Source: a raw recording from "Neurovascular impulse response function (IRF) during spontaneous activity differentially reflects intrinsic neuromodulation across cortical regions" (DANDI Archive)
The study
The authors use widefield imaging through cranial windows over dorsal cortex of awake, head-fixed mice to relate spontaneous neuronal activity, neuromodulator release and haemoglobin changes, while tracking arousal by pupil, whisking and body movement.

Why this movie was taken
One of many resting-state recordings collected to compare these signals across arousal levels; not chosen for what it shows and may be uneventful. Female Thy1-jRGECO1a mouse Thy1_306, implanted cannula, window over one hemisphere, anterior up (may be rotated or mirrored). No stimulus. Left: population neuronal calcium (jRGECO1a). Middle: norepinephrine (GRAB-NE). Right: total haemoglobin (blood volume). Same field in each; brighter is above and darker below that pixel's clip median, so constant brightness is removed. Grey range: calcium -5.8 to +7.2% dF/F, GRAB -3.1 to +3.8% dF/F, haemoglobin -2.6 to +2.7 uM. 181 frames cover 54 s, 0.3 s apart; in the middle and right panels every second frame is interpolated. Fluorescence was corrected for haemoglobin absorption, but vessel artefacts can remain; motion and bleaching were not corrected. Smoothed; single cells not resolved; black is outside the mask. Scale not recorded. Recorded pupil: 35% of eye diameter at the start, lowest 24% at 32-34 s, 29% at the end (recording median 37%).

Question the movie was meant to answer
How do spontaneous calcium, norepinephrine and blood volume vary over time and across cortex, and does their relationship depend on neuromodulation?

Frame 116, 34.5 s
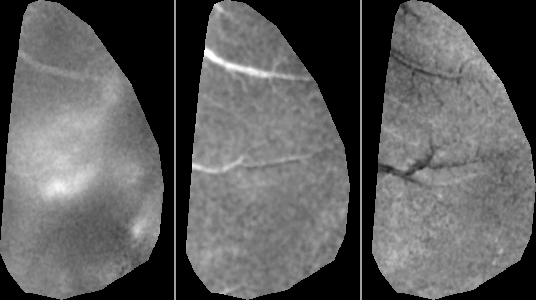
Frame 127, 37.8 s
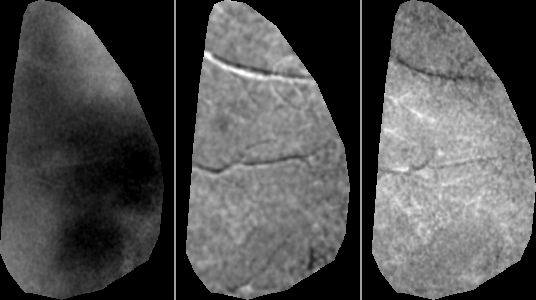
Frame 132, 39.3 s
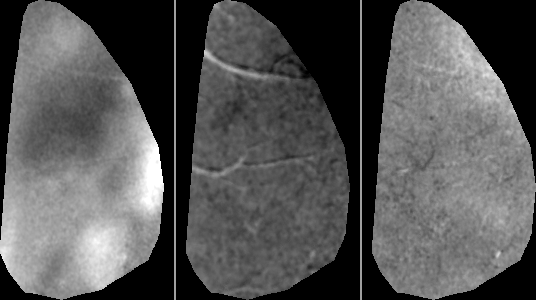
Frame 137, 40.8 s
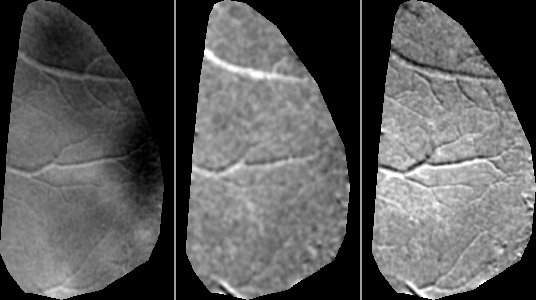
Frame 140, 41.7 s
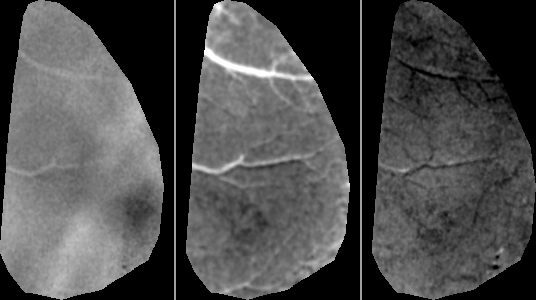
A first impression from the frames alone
Large surface vessels lose haemoglobin as the pupil reopens and mostly stay low while tissue blood volume keeps swinging. Seen: the medial end of the central vessel is bright at 30.6-32.4 s, near the pupil minimum. By 34.5 s both large vessels and their branches are dark along their length in haemoglobin and bright in GRAB-NE. The anterior vessel is dark in haemoglobin in most later sampled frames to 52.2 s, including 37.8 and 49.2 s when surrounding tissue is raised, and both vessels refill at 54.0 s. Exceptions and edge pairs occur (46.2, 47.7 s). The notes treat 34.2 s as an isolated event. Established: other work reports arterioles constricting on waking from sleep. Inference: arousal-linked constriction or emptying of large vessels, separate from local tissue coupling; whether they are arteries or veins is unknown. A lasting small brain shift is the main alternative.

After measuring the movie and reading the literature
Big brain-surface veins briefly lose blood signal
Once in one resting mouse, the large veins on the brain surface abruptly lost haemoglobin signal as the pupil reopened and the animal moved slightly; this resembles a vein response already reported in moving mice, but its cause is untested here and brain motion cannot be ruled out.

What can be counted comes first: one joint drop in both trunks, in one of six movies. The deciding tests, motion-corrected raw reflectance and vessel width aligned to accelerometer onsets, could not be run.

The vessels are probably veins: both widen toward the medial edge and gather branches there. This is inference, as there is no oxygenation map.

Brain motion is strong. The dominant pattern at these vessels is an edge pair that all three measured segments share. Separated from it, a symmetric loss of haemoglobin signal appears at 34.2 s (frame 115), within one 0.6 s sample, in both trunks and the lateral branch. It is the largest jump of the clip in the central trunk and second largest in the anterior vessel. Core and flanks both fall; a mask of other, mainly arterial, vessels shows no comparable drop. Simple in-plane motion does not explain this, but tilt or focus change remains possible. Only the central jump passes a conservative surrogate test (p=0.003; anterior p=0.48).

The lasting part is weaker. The anterior vessel stays low even when nearby tissue is raised (12 of 13 samples), but the central trunk recovers within about 2 s, and no lasting step is significant. The vein-shaped component had been sliding down since the clip began; extrapolating that line leaves little extra at 36-53 s. The 54.0 s refill is one final sample.

The pupil link rests on one coincidence. A consistent drop at dilation is seen in 0 of 2 suitable movies. In the same mouse one pupil reopening goes with a rise in the central trunk, though motion may contribute. In another mouse medial veins are visibly dark in haemoglobin and bright in GRAB at 16-18 s and 54 s, the latter without dilation, and arteries fill at pupil onset.

The movement link is also post hoc: 3 of 5 drop times fall in bins with raised movement, but two fall in quiet bins, one moving bin shows a rise, and the overall correlation is not significant.

My reading, at about 45%, is transient emptying of draining veins near a small movement, overlaid by drift and motion. GRAB brightening would then be residual haemoglobin shading, not norepinephrine; the mutant-sensor movie did not support or exclude this. Eyre et al. 2025 (PMC11931294, opened) reported an early fall in draining and meningeal veins at locomotion, sparing arteries. What is left as new is one event at quiet rest. The source paper was not found; its record says nothing of veins.

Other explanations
1. Image shift, tilt or focus change, about 30%. For: strong motion throughout; GRAB step large in A, smaller in C, nearly absent in L; edge-like residue around C in the difference map; lasting level in A. Against: core and flanks both fall and the other-vessel mask shows no comparable drop. Not testable further without raw frames.

2. Pupil-linked or arousal-linked emptying, about 18%. For: timing with the 24 to 29% pupil rise; detrended vein Hb against pupil r -0.66 (A), -0.69 (C), -0.72 (L), p=0.04, the permutation floor, largely one event; undetrended r for A is -0.06; other6 r -0.34, p=0.04, floor. Against: 0 of 2 clear-dilation movies show a consistent drop. In the same mouse (other5) the 46 to 53% dilation at about 34 s goes with a rise in C Hb (bin mean +9.0; GRAB rose too, so motion may contribute), and the 38 to 62% dilation shows no clear drop. other6 has a vein dip at 54 s without dilation. A small movement and pupil opening coincide at 34 s, so this and the main reading are not separable from that event alone.

3. Arteriolar constriction on arousal, about 3%. Against: medial tree shape; no drop in the other-vessel mask; arteries in other6 fill as the pupil starts to dilate (r 0.78 with pupil slope, p=0.04).

4. Venous oxygenation change misread as total Hb, about 4%; not testable here.

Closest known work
PMC11931294 (opened): Eyre et al. 2025, awake head-fixed mice. Same: total Hb in large veins draining to the sagittal sinus falls fast at movement onset while arteries do not; the drop does not scale with movement size; meningeal veins also fall and do not exceed baseline afterwards. They suggest pressure or space saving, without measuring pressure. Differs: averages of 2343 locomotion events, transient in draining veins. Left as new: at most one event during quiet rest without recorded locomotion, with a longer low in one vein that drift or motion may explain.

PMC4181491 (abstract only): most dural vessels constrict in locomotion. Differs: dural, two-photon diameter.

PMC7758068 (abstract only): blood volume and arteriole diameter higher in NREM and REM sleep than awake. Differs: sleep states, arterioles and tissue, not veins.

PMC12119086 (abstract only): haemodynamic occlusion contaminates fluorescence, relevant to bright GRAB in vessels.

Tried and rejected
Could processing produce it? Clip-median subtraction sets zero, so 'dark' after and 'bright' before are relative, but it cannot create a jump. Every second Hb and GRAB frame is interpolated, so frames 114 and 116 are not extra evidence. Taking every 6th 10-Hz frame gives 0.6 s timing at best and may alias breathing or brain motion. The authors' Hb correction can create opposite GRAB changes in vessels. Their two-wavelength Hb estimate can be distorted by motion or saturation. The clip is 54 s of a 600 s recording, so other pupil openings in it could not be checked.

Squared-motion artefact: no correlation with the squared antisymmetric score. A first mask method for other movies (GRAB variance) was too coarse, and in other5 picked a motion flank; those results are used only as 'no clear link'. Redone in a check with symmetric profiles (other5) and a vein mask from frame 181 (other6). That other6 trace is noisy and misses the darkness seen by eye at frames 55 and 61, so its negatives are weak. The mutant-sensor movie did not show the Hb-GRAB opposition (r -0.10 and -0.01), so it gives no support to the shading account. Pre-34 s components were not a clean artery map. A check failed on an import.

